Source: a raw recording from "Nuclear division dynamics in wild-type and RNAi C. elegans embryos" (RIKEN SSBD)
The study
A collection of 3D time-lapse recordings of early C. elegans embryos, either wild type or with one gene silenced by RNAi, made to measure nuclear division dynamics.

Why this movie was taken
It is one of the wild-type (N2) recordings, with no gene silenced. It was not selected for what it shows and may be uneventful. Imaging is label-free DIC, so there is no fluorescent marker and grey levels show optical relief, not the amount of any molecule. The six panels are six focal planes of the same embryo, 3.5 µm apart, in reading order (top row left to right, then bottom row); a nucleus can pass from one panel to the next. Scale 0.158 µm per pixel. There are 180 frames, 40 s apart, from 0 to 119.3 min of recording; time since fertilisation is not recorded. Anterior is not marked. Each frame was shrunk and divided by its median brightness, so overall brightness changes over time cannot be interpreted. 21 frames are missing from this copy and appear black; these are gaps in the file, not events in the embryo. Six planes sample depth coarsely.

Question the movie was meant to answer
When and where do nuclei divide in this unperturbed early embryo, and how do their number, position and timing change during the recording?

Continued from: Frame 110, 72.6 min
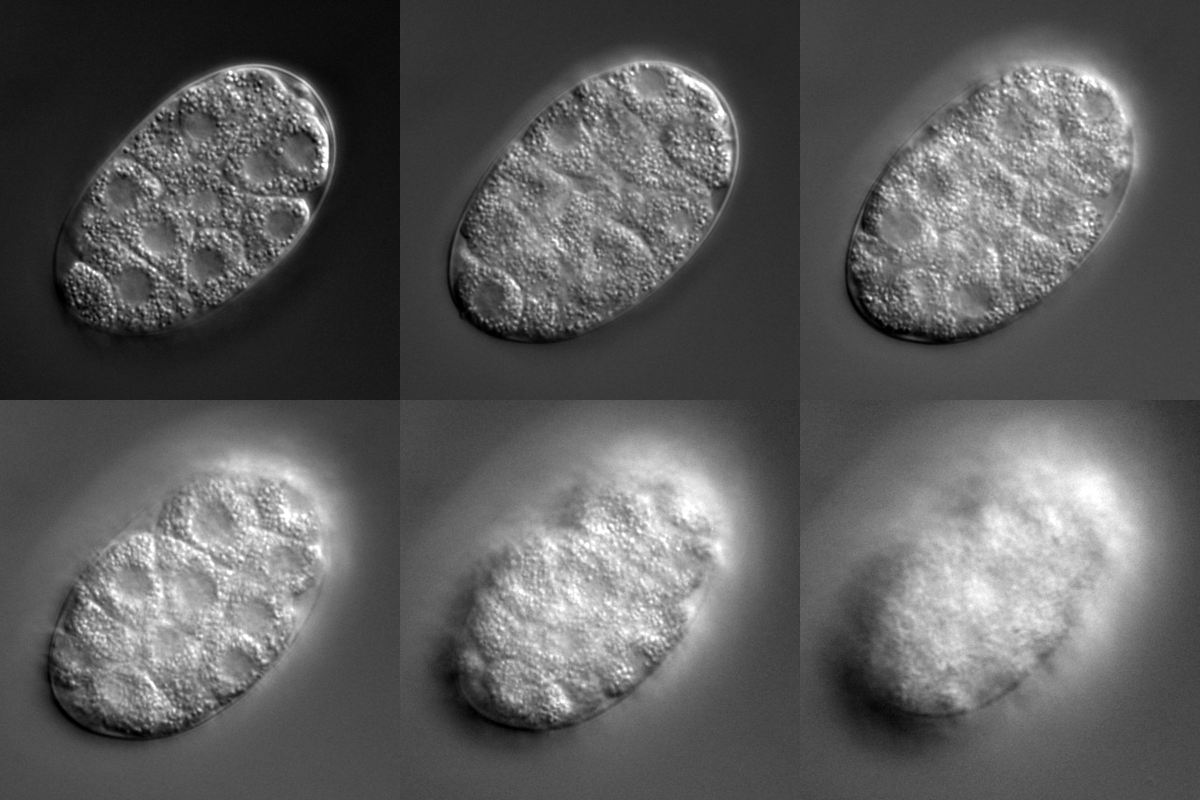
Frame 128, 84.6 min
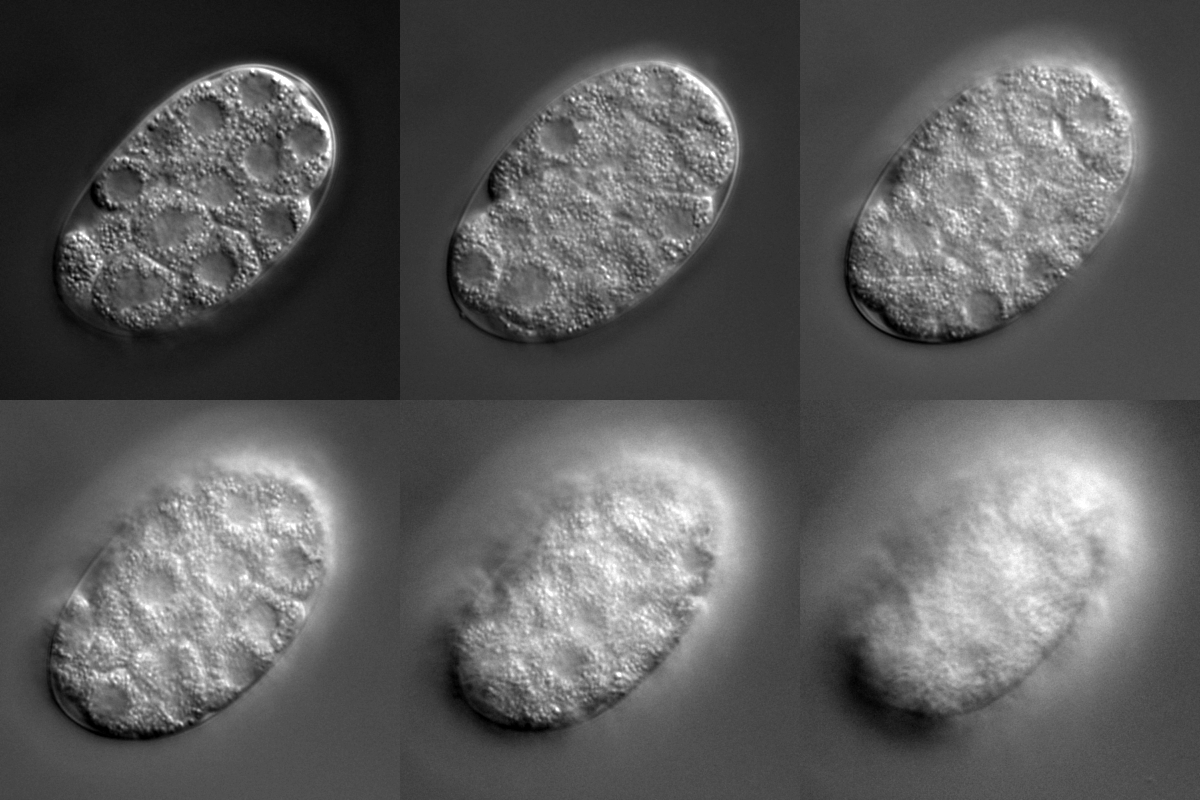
The MS daughters have probably divided while the AB cells stay in interphase, and the E cells may be starting gastrulation. MSa and MSp still have large nuclei at 74.6 min. These blur into broader clear zones by 76.6 min and are gone by 78.6-80.6 min, when granular cytoplasm has filled the deep ventral notch between MSa and presumptive Ea. I cannot trace every new wall, so about 26 cells is an estimate.

Ea keeps its nucleus, which lies about 3 µm further from the ventral surface by 84.6 min. The small posterior cell, perhaps P4 or D, shifts about 3-4 µm anteriorly along the ventral flank, opening a gap at the pole and a cleft ahead of it. In other work, apical myosin constriction draws Ea and Ep inward at this stage while MS descendants and P4 cover them. The geometry fits, but enclosure is not visible.

Two large posterior shallow nuclei, probably C's daughters, swell until 80.6 min, then become ragged by 84.6 min, suggesting mitotic entry.

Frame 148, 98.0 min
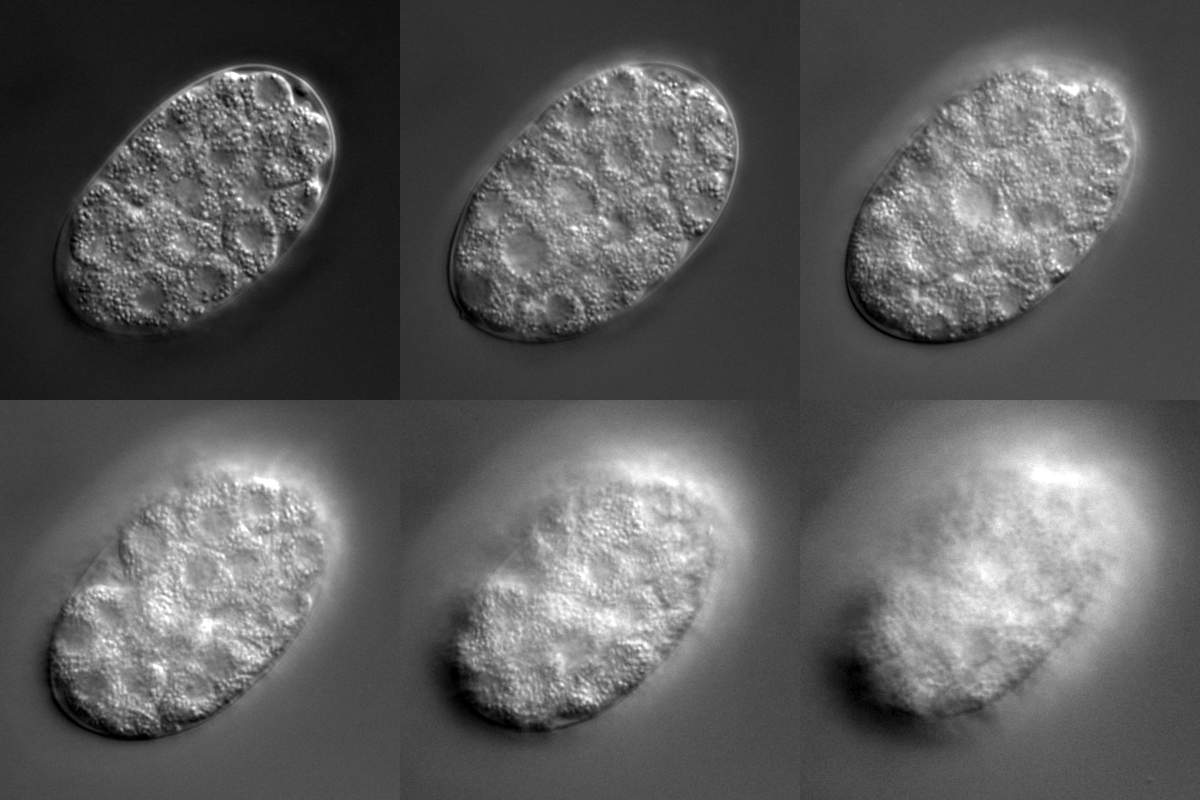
The embryo passes through C and AB division rounds while two presumptive E cells stay in interphase and move inward, strengthening the case for gastrulation. One C daughter forms a long clear zone by 86.6 min, probably anaphase, and two small nuclei replace it by 89.3 min; its posterior sister's nucleus is lost over the same period.

AB nuclei then blur or stretch around 91 min, and small nuclei and new walls spread through the embryo by 96-98 min. This AB round follows the last by about 23-25 min, continuing the lengthening. Lineage timing predicts about 44 cells, but I cannot count them all.

Presumptive Ea's large nucleus now lies near the embryo's centre, with Ep's behind it. Neighbours have closed the ventral cleft in the shallow planes, although a depression persists deeper. Both E nuclei also rise about one plane, so some roll may contribute. In other work, a prolonged E-cell interphase allows ingression before division; apical myosin drives it but is invisible here.

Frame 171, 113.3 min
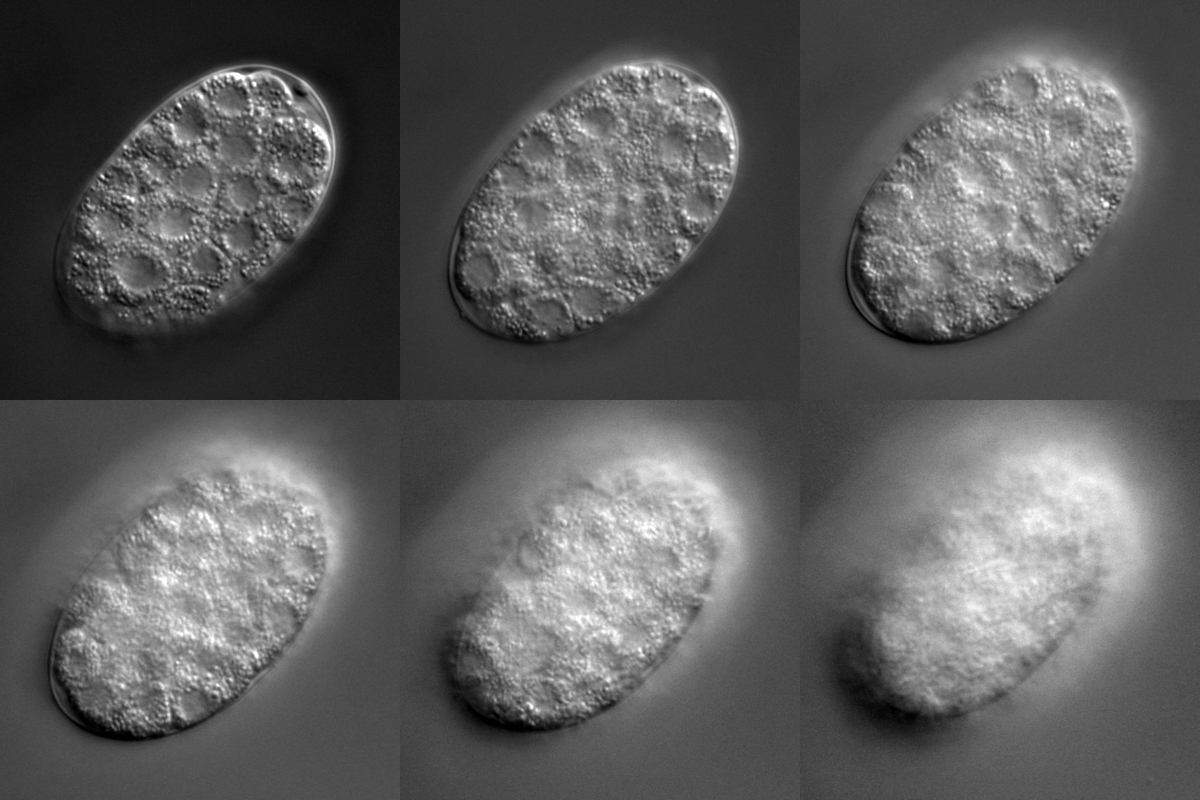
The two presumptive E cells divide inside the embryo as neighbours close over the remaining ventral depression. Their large nuclei give way at 100.0-100.6 min to broad clear zones in two rounded central cells, probably with spindles. The anterior one pinches into two lobes by 102.0-102.7 min, and small nuclei lie on either side of new walls by 104.0-106.0 min. I cannot follow the posterior cell's cleavage fully, so the complete E2-to-E4 division is likely rather than proven. It comes about 42 min after E divided; in other work, Ea and Ep cycles last about 40-42 min, against 22-24 min for the MS daughters (PMC4152275), which leaves time to ingress first.

The deep ventral cleft sharpens at 100.6-103.3 min as cells on both sides bulge, possibly MS descendants rounding for mitosis. It shrinks by 108.0 min and is nearly smooth by 110.6-113.3 min. Such covering would support gastrulation, although residual roll could contribute.

At the posterior end, one nucleus enlarges by 108.0 min, is lost by 110.6 min, and a smaller one appears at 113.3 min; this is possibly D dividing. Most visible shallow nuclei, presumably AB-derived, grow and sharpen, so that lineage remains largely in interphase.

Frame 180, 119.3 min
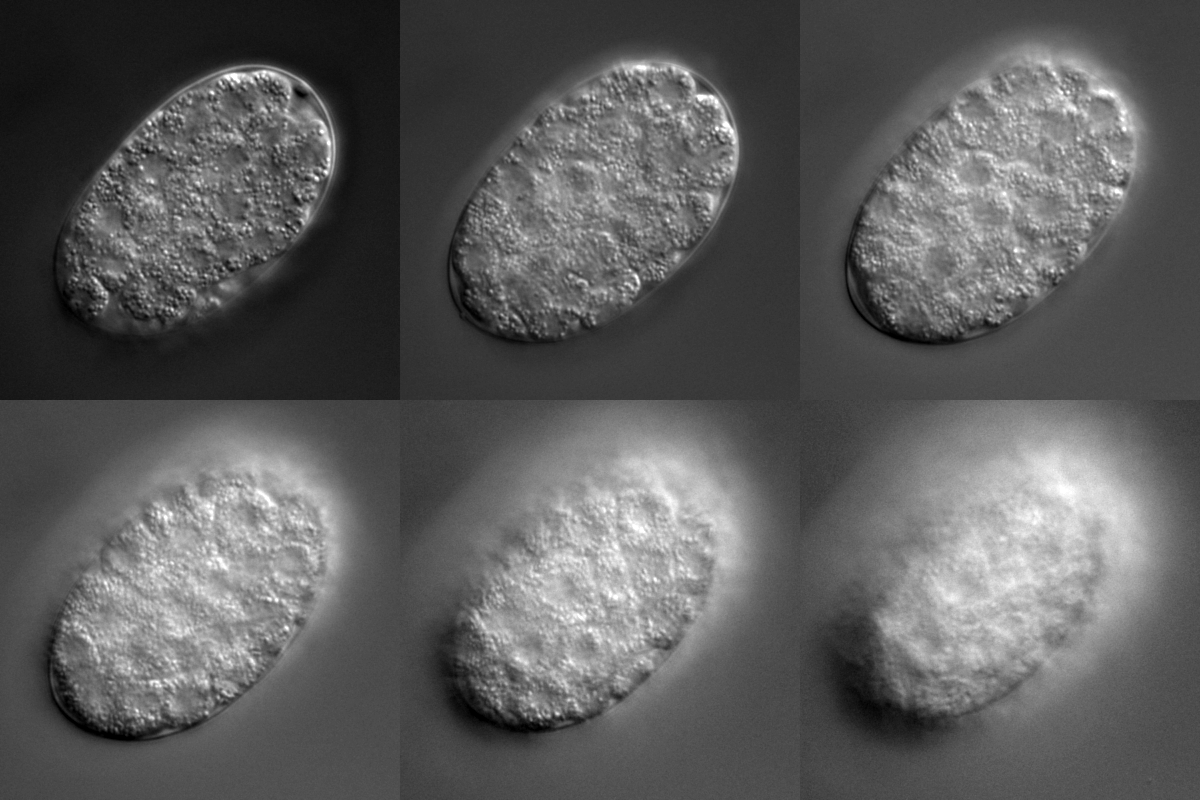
The AB lineage is probably beginning another near-synchronous round, while a few interior cells stay in interphase. Most shallow nuclei remain distinct until 115.3 min, widen into irregular clear zones by 116.0-117.3 min, and are largely replaced by granular cytoplasm by 118.6-119.3 min. Envelope breakdown and spindle assembly would explain this. Rounded lobes and new posterior clefts suggest cytokinesis is starting, but I cannot trace individual daughters. The last AB round began about 25 min earlier, so its cycle remains long; in other work, this round takes AB from 32 to 64 cells.

Inside the embryo, several small nuclei already visible in the third plane at 113-115 min stay smooth through 119.3 min. They lie where the E cells divided, so some are probably E daughters, which would remain in interphase while AB divides around them.

The shallow ventral-posterior outline becomes more indented, probably as dividing cells round up, so closure is not simply progressive. The recording ends with this round incomplete, its lineage-specific timing still evident.

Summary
The zygote turns one polarised cytoplasm into lineages that divide on different clocks. The joined pronuclei centred and rotated by 1.3 min, after which an unequal cleavage made a larger AB and a smaller P1 (about 7-9 min). AB divided at about 20.7-22 min and P1 about two minutes later. The four cells then rebuilt their nuclei and repacked within the shell. The AB daughters entered anaphase together at about 34 min and had cleaved by 35 min, EMS followed at 39 min and P2 at 43-44 min, giving eight cells. Further AB rounds came near 50, 68, 92 and 117-119 min, with MS, E and C dividing separately between 57 and 64 min and P3 probably near 67-69 min. Two presumptive E cells moved inward from about 84 min and divided near 101-103 min as neighbours covered them, consistent with gastrulation. From other work, PAR polarity, cortical dynein and lineage-specific mitotic regulators underlie the asymmetry and timing, while adhesion, actomyosin and shell confinement shape the packing. None of these molecules is visible here.

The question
The movie answers this clearly to eight cells and partly afterwards. Nuclei number one per cell at 10.7, 28.7 and 45.3 min, and about twelve are found at 54.7 min. Later totals (about 15 at 62.6 min, about 24 at 72.6 min) are estimates, and crowding prevents a final count. AB rounds are spaced roughly 14, 16, 18, 25 and at least 25 min apart, so cycles lengthen. Nuclei spread from the midline pair at 0.0 min through all depths. The frames at 24.0, 39.3 and 62.6 min show the lineage offsets. Following each division keeps ABp dorsal and EMS ventral throughout. Missing frames and coarse depth limit precision.

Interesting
1. Presumptive E cells waited about 42 min between divisions, against roughly 20 min for their mother, while moving inward; published lineages give 40-42 min (PMC4152275). The pause may give them time to ingress before mitotic rounding. The delay is fairly secure, and the anterior cell's cleavage is visible, but identities rest on position and timing. Tracking histone and membrane markers, then forcing early E-cell mitosis, would test this.

2. Nuclei at opposite depths moved in opposite directions around 48-51 min, as the AB granddaughters entered mitosis. Mitotic rounding may drive or release rolling inside the shell. Confidence is moderate, because individual rearrangements also occurred, and a similar abrupt shift at 34 min came mainly with the AB daughters' anaphase through depth. Full-volume tracking with a shell landmark, with and without delayed mitosis, would separate these.

3. ABa's daughters were skewed along the egg axis at 35.3 min, possibly the first left-right asymmetry, produced by chiral cortical flow (PMC4269833). The shallow daughter lay more anterior, which is the normal handedness if the image is unmirrored. Confidence is low to moderate, because that orientation is unverified. Imaging cortical myosin in embryos of known orientation, with chirality regulators perturbed, would test it.

